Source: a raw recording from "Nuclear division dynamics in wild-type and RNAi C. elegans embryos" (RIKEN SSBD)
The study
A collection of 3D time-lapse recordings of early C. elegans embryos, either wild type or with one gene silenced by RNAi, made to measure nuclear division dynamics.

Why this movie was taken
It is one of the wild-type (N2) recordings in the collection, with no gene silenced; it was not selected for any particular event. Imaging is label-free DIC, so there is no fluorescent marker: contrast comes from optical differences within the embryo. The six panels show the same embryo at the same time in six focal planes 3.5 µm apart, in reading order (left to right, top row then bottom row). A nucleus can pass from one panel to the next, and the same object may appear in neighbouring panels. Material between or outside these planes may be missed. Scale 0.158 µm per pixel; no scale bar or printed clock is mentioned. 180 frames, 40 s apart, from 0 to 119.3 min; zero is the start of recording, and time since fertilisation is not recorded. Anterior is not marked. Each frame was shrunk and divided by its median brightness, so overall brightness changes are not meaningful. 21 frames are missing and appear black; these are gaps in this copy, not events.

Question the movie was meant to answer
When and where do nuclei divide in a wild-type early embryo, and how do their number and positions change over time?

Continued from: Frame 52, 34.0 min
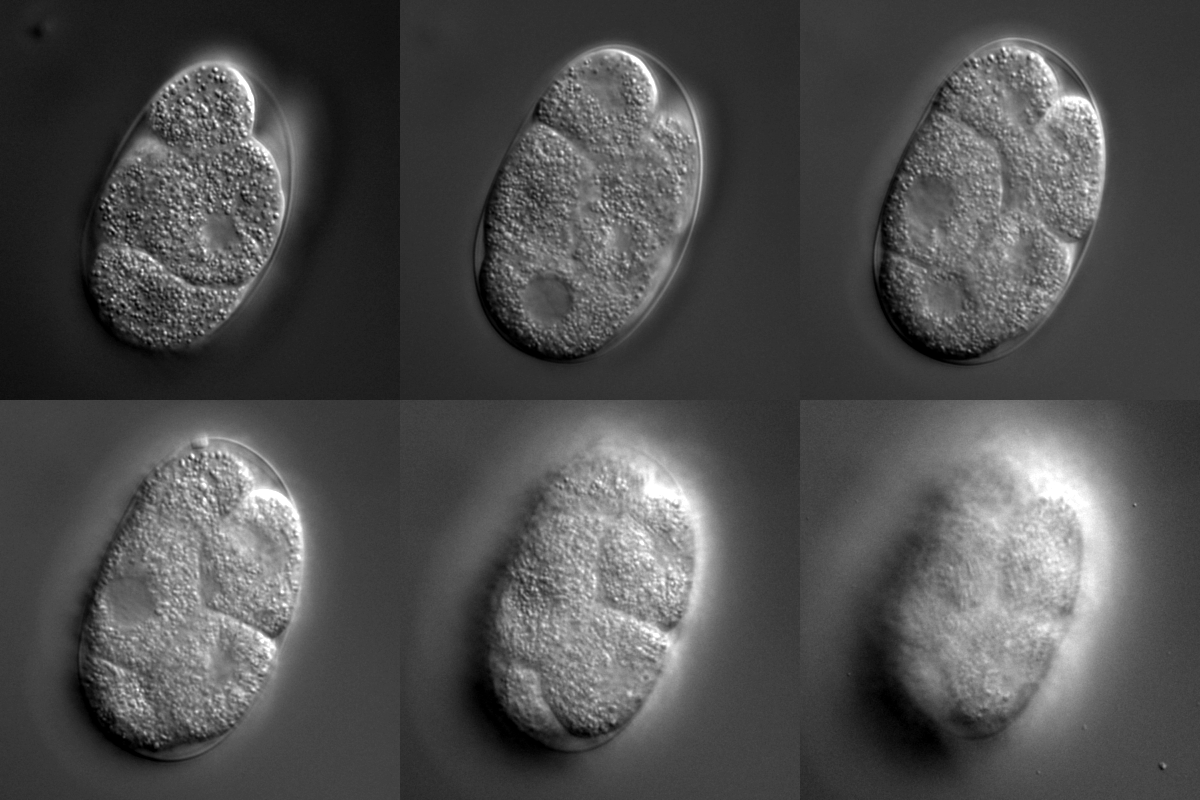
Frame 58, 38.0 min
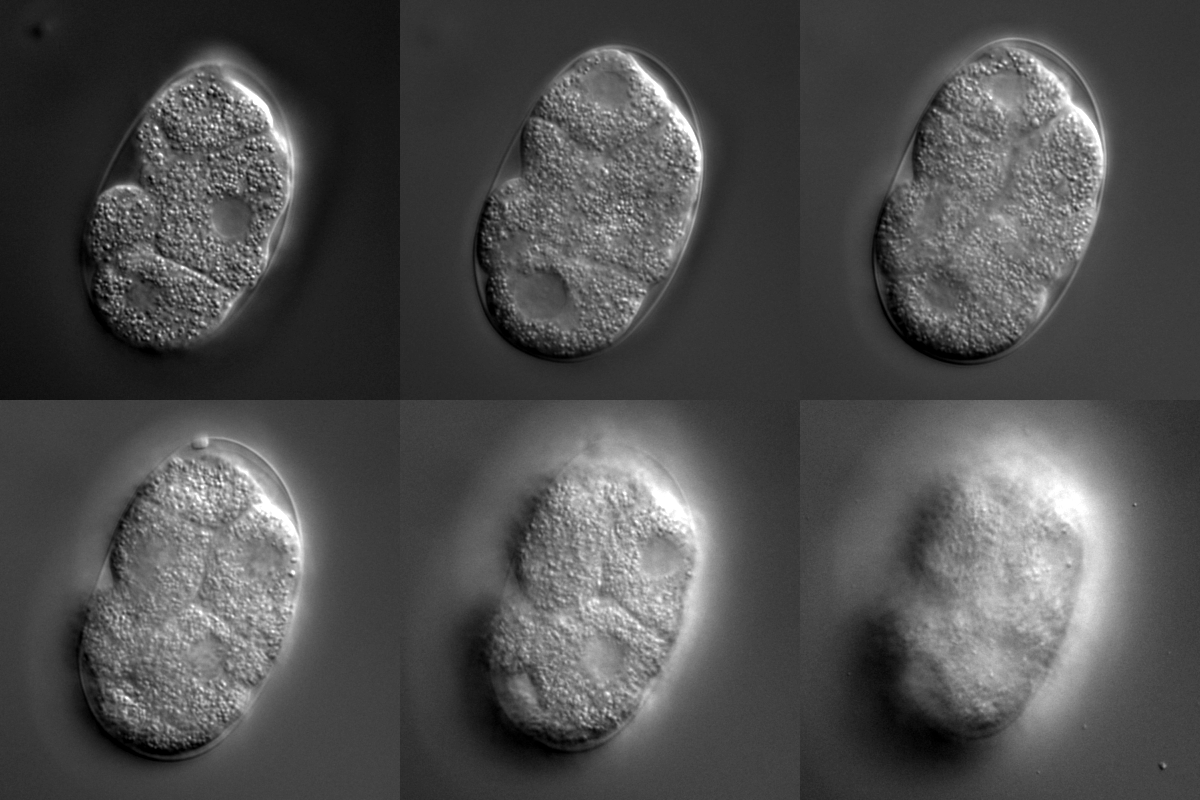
EMS has gone through mitosis and is now in cytokinesis, the next step in the staggered schedule. Its nucleus was visible at 35.3 min but had dissolved into a diffuse clear zone by 36.7 min, so its envelope broke down roughly 5 min after those of the AB cells. By 38.0 min a notch cuts into EMS's ventral flank between an anterior lobe, presumptive MS, and a posterior lobe, presumptive E, next to P2. No complete boundary is resolved, so the furrow is probably still closing.

This cleavage implies a roughly anterior–posterior spindle. In other embryos, P2's Wnt/Src signals orient that spindle and make E differ from MS, giving E its gut fate; only the geometry is visible here.

Distinct nuclei have returned in ABal, ABar, ABpl and ABpr, so the AB nuclear divisions left unresolved earlier are complete. P2 keeps a large, intact nucleus, last in the sequence and probably in prophase.

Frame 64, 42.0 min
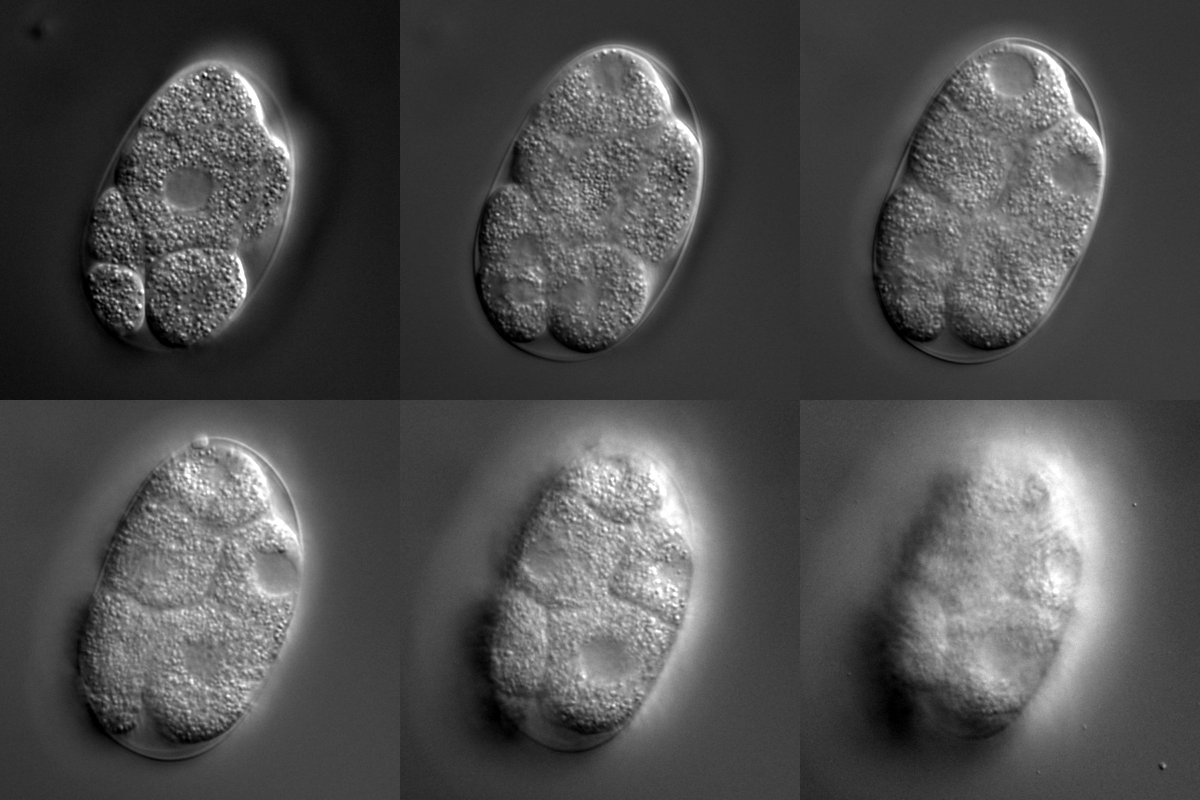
The embryo has reached the eight-cell arrangement as P2, the last cell in this round, divides unequally. P2's round nucleus was still visible at 38.7 min and lost its outline from about 39.3 min, about 3 min after EMS's. A granule-poor zone then stretched across the posterior end, and by 41.3 min a furrow was entering from the posterior pole. Now the small ventral daughter, presumptive P3, lies beside E, and the larger dorsal one is presumptive C. They look separate in the first plane, and in the second a cleft runs between two clear zones where nuclei are probably reforming, so cytokinesis is complete or nearly so. In other embryos, P2 reverses its PAR polarity, placing its germline daughter next to E.

MS and E have rebuilt nuclei and share a boundary, so EMS's division is complete. ABpl's nucleus has moved ventrally and anteriorly by about 9 µm since 38.0 min, probably as the whole cell migrates. All four AB granddaughters remain in interphase or prophase, their nuclei enlarging.

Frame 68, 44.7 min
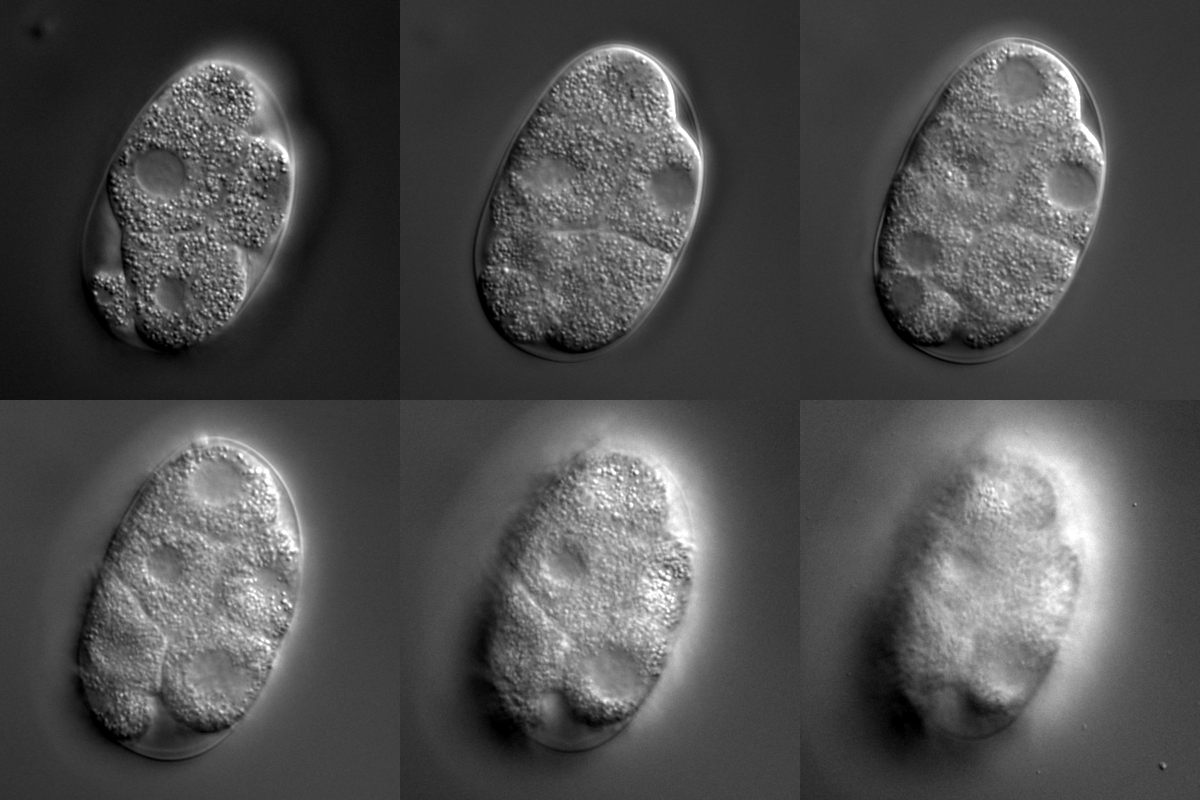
P2's daughters have rebuilt their nuclei, completing the eight-nucleus stage. C's nucleus is faint at 43.3 min and distinct by 44.0 min in the first plane, when P3's also becomes clear in the third. A boundary surrounds much of P3 there.

The cells are meanwhile rearranging without dividing. ABpl's nucleus keeps moving ventrally and anteriorly, another 3 to 4 µm since 42.0 min, supporting migration of the whole cell over its ventral neighbours. E has withdrawn from the leftmost plane, where it bordered ABpl at 42.0 min, leaving a fluid-filled gap under the shell beside ABpl and above P3. ABpl's motor is probably cortical actomyosin with changing adhesion, though squeezing by neighbours could contribute. ABar's nucleus has shifted toward the left, now sharpest in the second and third planes.

All four AB nuclei remain large and intact, so these cells are probably nearing mitosis. P3 and C, the latest to exit, have the youngest nuclei, preserving the lineage stagger.

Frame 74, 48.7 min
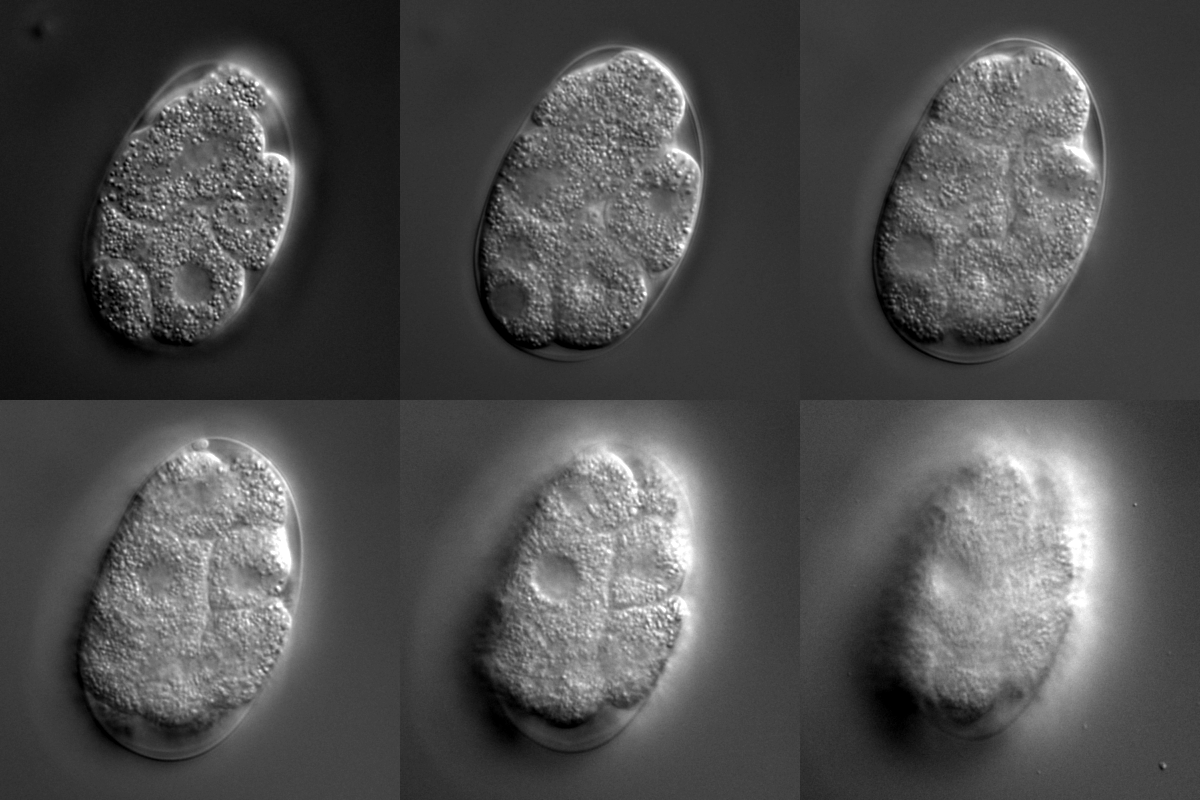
All four AB granddaughters have entered mitosis almost together, about 15 min after their mothers, while MS, E, C and P3 remain outside it. ABpl's nuclear outline softened by about 46.7 min and those of ABal, ABar and ABpr by about 47.3 min, leaving diffuse granule-poor zones, so envelope breakdown was probably nearly synchronous across the lineage.

Cell shapes then changed quickly. From 48.0 min new clefts entered the dorsal flank, and by 48.7 min boundaries outlined a compact dorsal cell in the fourth and fifth planes beside MS, consistent with anaphase and early cytokinesis. Sister pairs cannot all be matched, and some boundaries may be old contacts sharpened by mitotic rounding.

MS, E, C and P3 keep round nuclei, and those of MS and C have grown, as expected during interphase import and replication. P3's nucleus has moved from the third plane to the second as the posterior cleft beside ABpr closed, so ABpr's dividing, spreading mass probably pushed P3 leftward.

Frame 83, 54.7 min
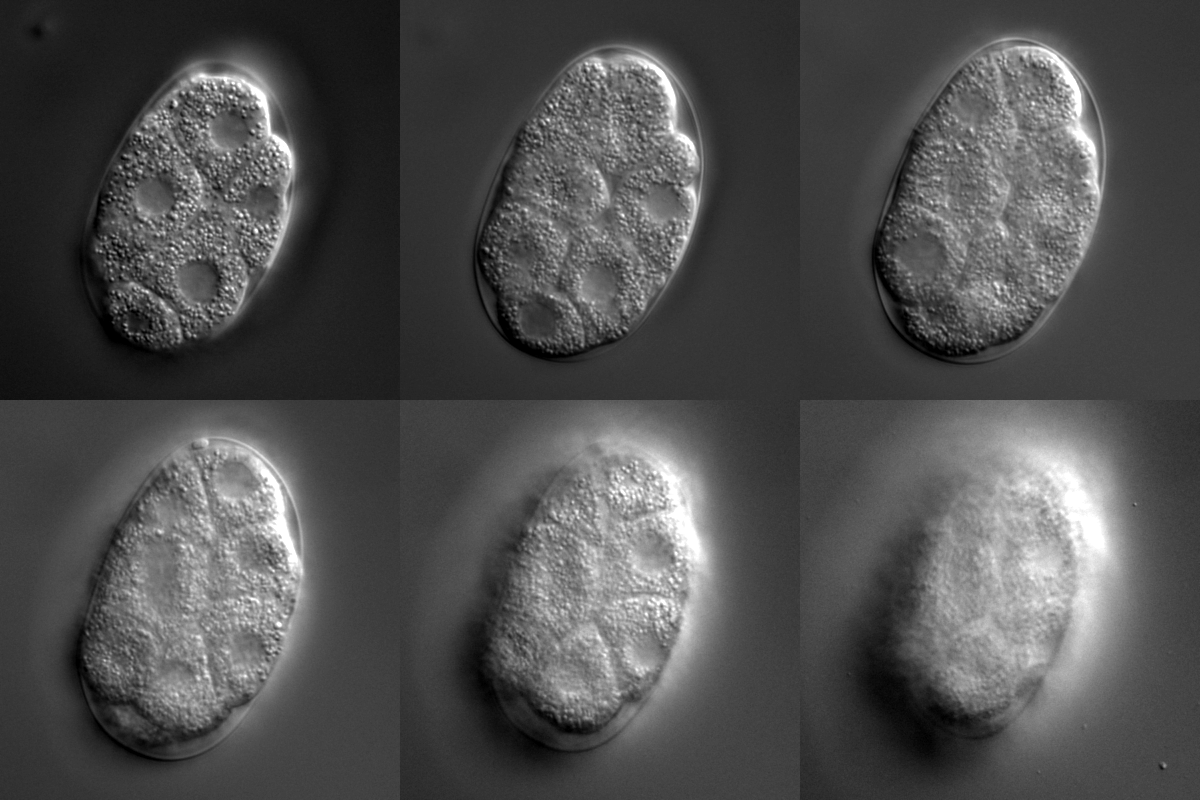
The AB lineage has completed its third round, giving eight AB cells and, with MS, E, C and P3, a twelve-cell embryo. In the first plane an oblique granule-poor zone at 49.3 min gave way by 50.7 min to a cleft between two lobes, each with a clear nucleus, so these are probably sisters just out of anaphase. By 54.7 min I can place eight probable AB nuclei across the first five planes, though the deepest are faint. Their similar stage supports near-synchronous division. The new cells have since spread against each other and toward the anterior shell, closing clefts as mitotic tension probably falls.

MS is the next to enter mitosis. Its nucleus was still distinct at 53.3 min but is now a diffuse, elongated clear zone in the fourth plane, so its envelope has probably broken down, about 18 min after EMS's and 7 min after the AB cells'. E, C and P3 keep round nuclei; C's is enlarged and E's may be in prophase. In other embryos E follows MS closely, and the germline cell P3 divides late.

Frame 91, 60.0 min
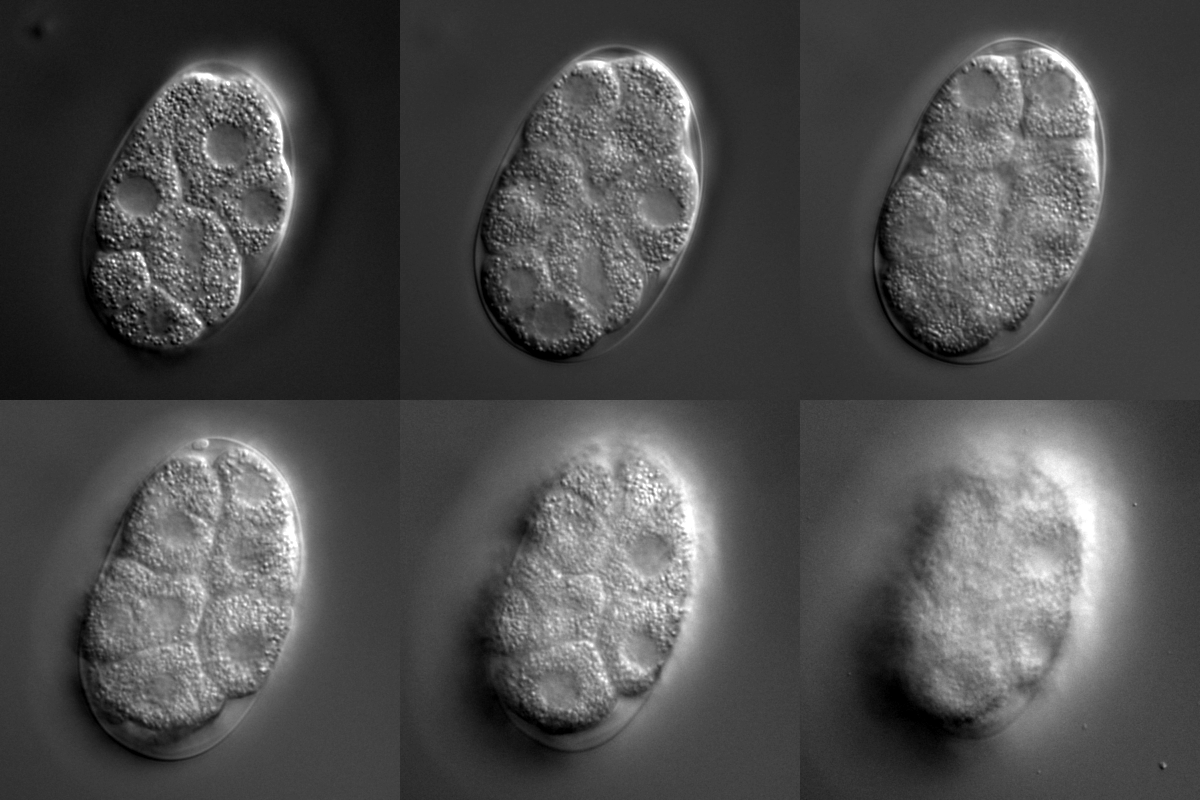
The embryo has advanced to 14 cells as MS and E divided in quick succession, and C has now entered mitosis. MS's elongated spindle zone gave way by 57.3 min to a transverse boundary reaching a ventral notch in the third and fourth planes. The cells on either side, each with a reforming nucleus, are presumptive MSa and MSp.

E's nucleus was still recognisable, though its edge was softening, at 56.0 min but gone by 57.3 min, when a ventral cleft already separated two lobes. Faint nuclei now mark presumptive Ea and Ep, so E followed MS by about 2 min. In other embryos these are the gut precursors that later move inward; no ingression is evident here.

C rounded up, pulling away from the posterior dorsal shell. Its nucleus lost its round outline around 59 min, and a granule-poor zone now stretches along the cell, probably a metaphase or early-anaphase spindle. P3 still keeps an intact nucleus, preserving the germline delay, while the AB nuclei remain in interphase or prophase.

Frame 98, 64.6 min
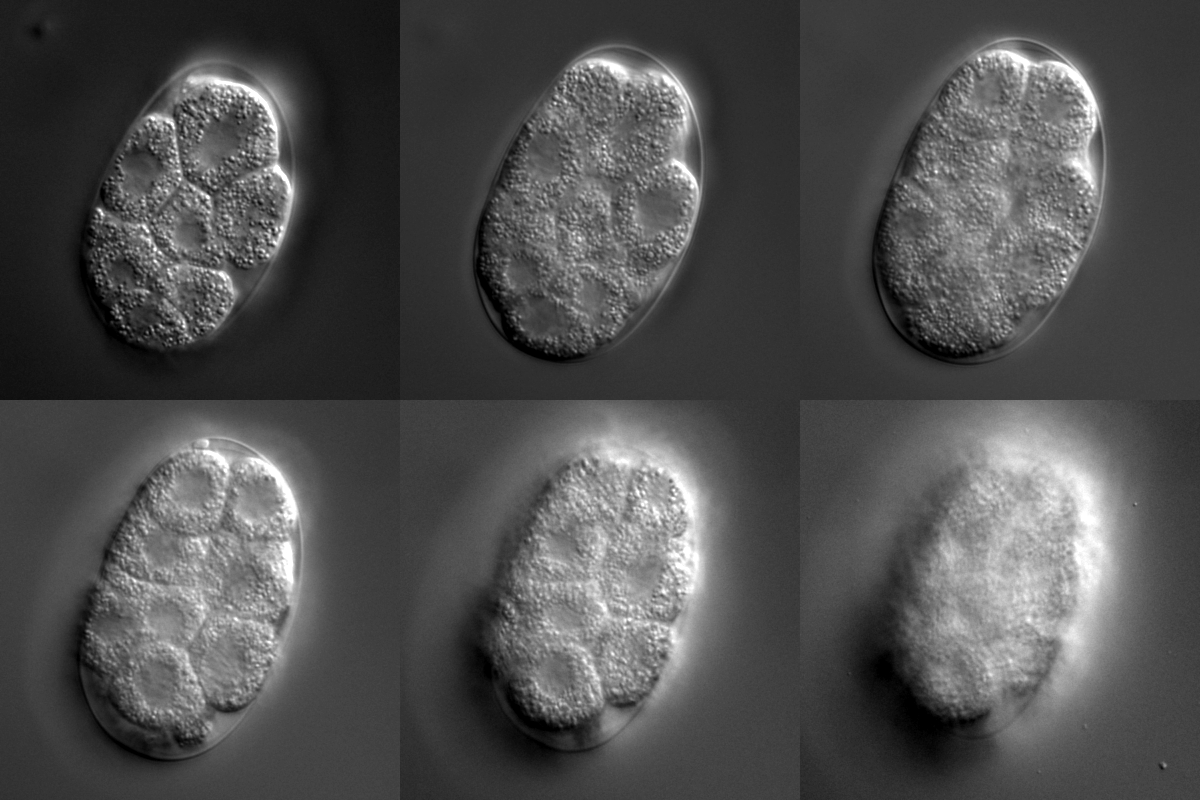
C has divided, bringing the embryo to 15 cells, and the AB lineage is now starting its next mitosis. A furrow notched C's dorsal flank at 60.6 min, and by 61.3 min a deep cleft separated an anterior lobe, presumptive Ca, from a posterior one, presumptive Cp. This rapid pinching suggests C was in anaphase at about 60 min. Ca's nucleus is forming by 63.3 min and distinct in the first plane by 64.6 min; Cp's is fainter, in the second.

The AB cells rounded up by 63.3 min, deepening the notches between them while their nuclei were still sharp. From 64.0 min several of these nuclei lost their crisp edges, leaving broad, irregular clear zones, so envelopes are probably breaking down about 17 min after the previous AB round, slightly longer than the last interval. Rounding before breakdown fits rising actomyosin tension in prophase.

P3's nuclear outline is also softening in the second plane, possibly late prophase. The MS daughters remain in interphase.

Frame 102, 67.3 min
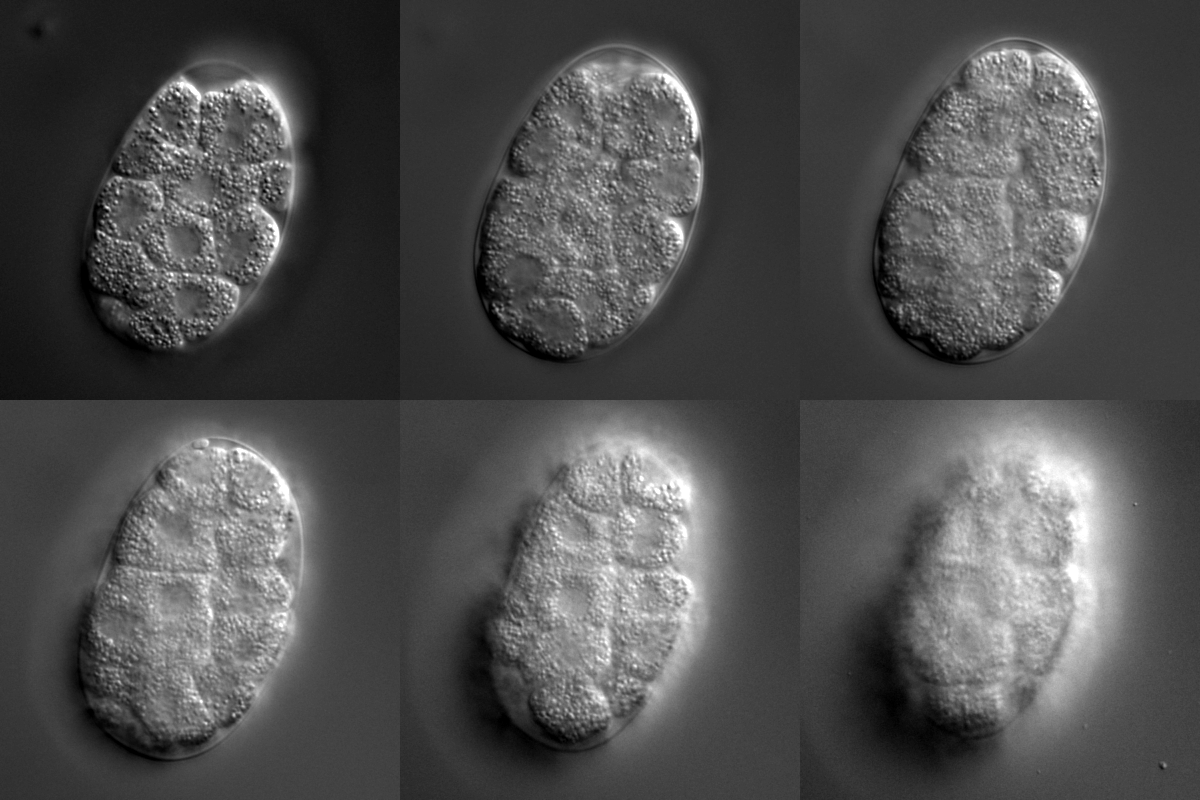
The AB lineage is passing through its fourth division, as its eight cells cleave toward sixteen in a near-synchronous wave. At 65.3 min several cells were still broad, with diffuse clear zones and changing outlines. By 66.6 min new boundaries and dorsal notches split the anterior and dorsal mass into smaller profiles, consistent with anaphase and actomyosin cleavage within about 3 min of probable envelope breakdown. The large posterior AB cell lost its round outline, and by 67.3 min the sixth plane shows a boundary separating a posterior lobe. Not every sister pair can be resolved.

P3 is dividing at almost the same time. Its nucleus lost contrast from 65.3 min, and at 66.6 min the cell was a crescent with an elongated clear zone in the second plane, probably an anaphase spindle. By 67.3 min a notch and a boundary separate a small ventral lobe from a rounded posterior one, so it is in cytokinesis. If P3 and all eight AB cells finish, the embryo will have 24 cells. Presumptive Ca and Cp keep round nuclei in the first plane, and presumptive MS daughters do so in the fourth, so these cells remain outside the wave.

